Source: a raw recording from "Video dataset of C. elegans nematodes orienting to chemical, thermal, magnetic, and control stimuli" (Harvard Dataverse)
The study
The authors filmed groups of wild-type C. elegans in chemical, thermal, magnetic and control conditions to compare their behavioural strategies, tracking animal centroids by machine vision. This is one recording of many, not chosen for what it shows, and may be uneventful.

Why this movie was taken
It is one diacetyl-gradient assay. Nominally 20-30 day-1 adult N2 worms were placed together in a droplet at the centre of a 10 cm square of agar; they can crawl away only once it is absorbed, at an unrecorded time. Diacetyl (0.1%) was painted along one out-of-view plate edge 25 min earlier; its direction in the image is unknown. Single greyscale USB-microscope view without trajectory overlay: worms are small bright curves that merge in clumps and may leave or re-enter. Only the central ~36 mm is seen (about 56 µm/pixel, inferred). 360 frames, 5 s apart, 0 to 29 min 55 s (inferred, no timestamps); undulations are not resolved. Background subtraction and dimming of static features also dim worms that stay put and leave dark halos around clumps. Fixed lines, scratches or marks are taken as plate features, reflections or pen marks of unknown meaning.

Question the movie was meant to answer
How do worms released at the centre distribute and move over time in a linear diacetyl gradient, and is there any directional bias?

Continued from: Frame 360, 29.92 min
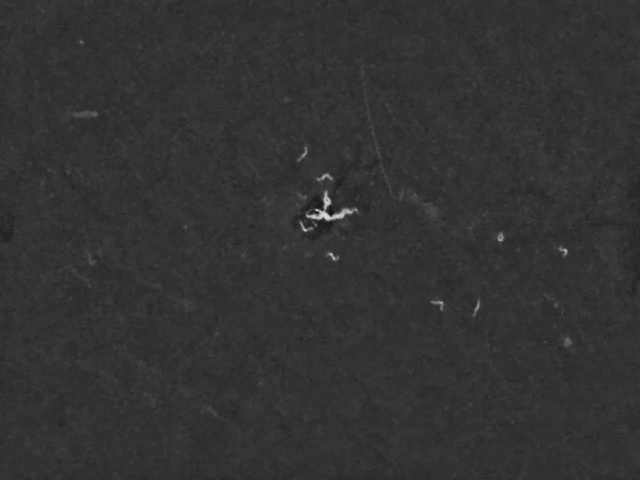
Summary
*C. elegans* crawls by passing body bends against wet agar. From other work, it climbs odour gradients by suppressing turns when AWA-sensed diacetyl rises, and by gradual steering [PMC6054637]. Here most animals began in a merged mass at the release point (0.00 min), probably held by residual liquid. The mass loosened, opened at 7.50 min, regathered by 8.25 min, and sent out single worms that often returned (13.42 min). It broke apart abruptly at 16.92 min into about ten separate crawlers. Runs at 100-280 µm/s then alternated with tight curls that reopened, many probably omega turns, though one worm coiled repeatedly near 24 min without leaving. One runner reached nearly 20 mm before leaving view; others turned back or paused. Free worms were farthest out, about 10 mm on average, at 22-24 min; after that, fewer stayed free in view and many lingered, turned or exchanged with the centre. At 29.92 min many bodies still lay at the release point, so whatever traction the worms had gained, dispersal remained partial.

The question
The movie answers partly. Distribution over time is clear: a central mass (0.00 min), limited departures (13.42 min), scatter on several sides (17.92 min), then a persistent central clump with scattered individuals (21.09 and 29.92 min). A one-sided distribution does develop. Free worms were evenly spread at 17-18 min, but lay on average about 3 mm toward one side by 20-21 min and about 6 mm by 22-26 min. Three of the four animals that clearly left the view went out on that side, and the four distant worms at 29.92 min were all there. Whether diacetyl caused this is not resolved. The gradient's direction is unknown, few animals were free, one of them stood still for ten minutes, and headings stayed mixed. In no-odour recordings from the same dataset, free worms lay up to 7 mm to one side for several minutes in one (LINCTRL_3) and ended with little offset in another (LINCTRL_8), so a skew of this size can arise without odour. Weak attraction therefore cannot be excluded.

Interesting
First, the group scattered within 15 s at 16.92 min, and several released worms then crawled at about 200 µm/s, faster than most earlier crawling. Loss of the last liquid film could free the clump. A shared jolt is less likely, because a fast runner had left by 16.4 min and a distant worm was already moving inward before the break-up. A no-odour recording (LINCTRL_8) also kept its worms clumped until about 18-20 min, so late release does not need diacetyl. I am confident of the scatter, not its cause. Vary droplet volume, record vibration and film the drying edge.

Second, worms returned to the clump from several millimetres away, and active animals kept joining it at 20.42 and 25.67 min, although at least one inbound worm probably passed by (29 min). Local search, contact, moisture or secreted cues could retain them; indole ascarosides, for example, attract wild-type hermaphrodites [PMC3254649]. Returns are fairly certain, though identities in the crowd are not. Compare return rates with simulated random search, after removing the clump, and in *daf-22* mutants, which lack short-chain ascarosides.

Third, a few animals barely travelled: the hooked worm throughout, one stopped about 10 mm out from about 19.75 min, and the straight worm beside the hub for most of the recording. Injury, quiescence or individual behavioural state could explain this. Low travel is certain, its cause is not. Film at higher resolution, score pumping and touch responses, and retest individually marked worms.

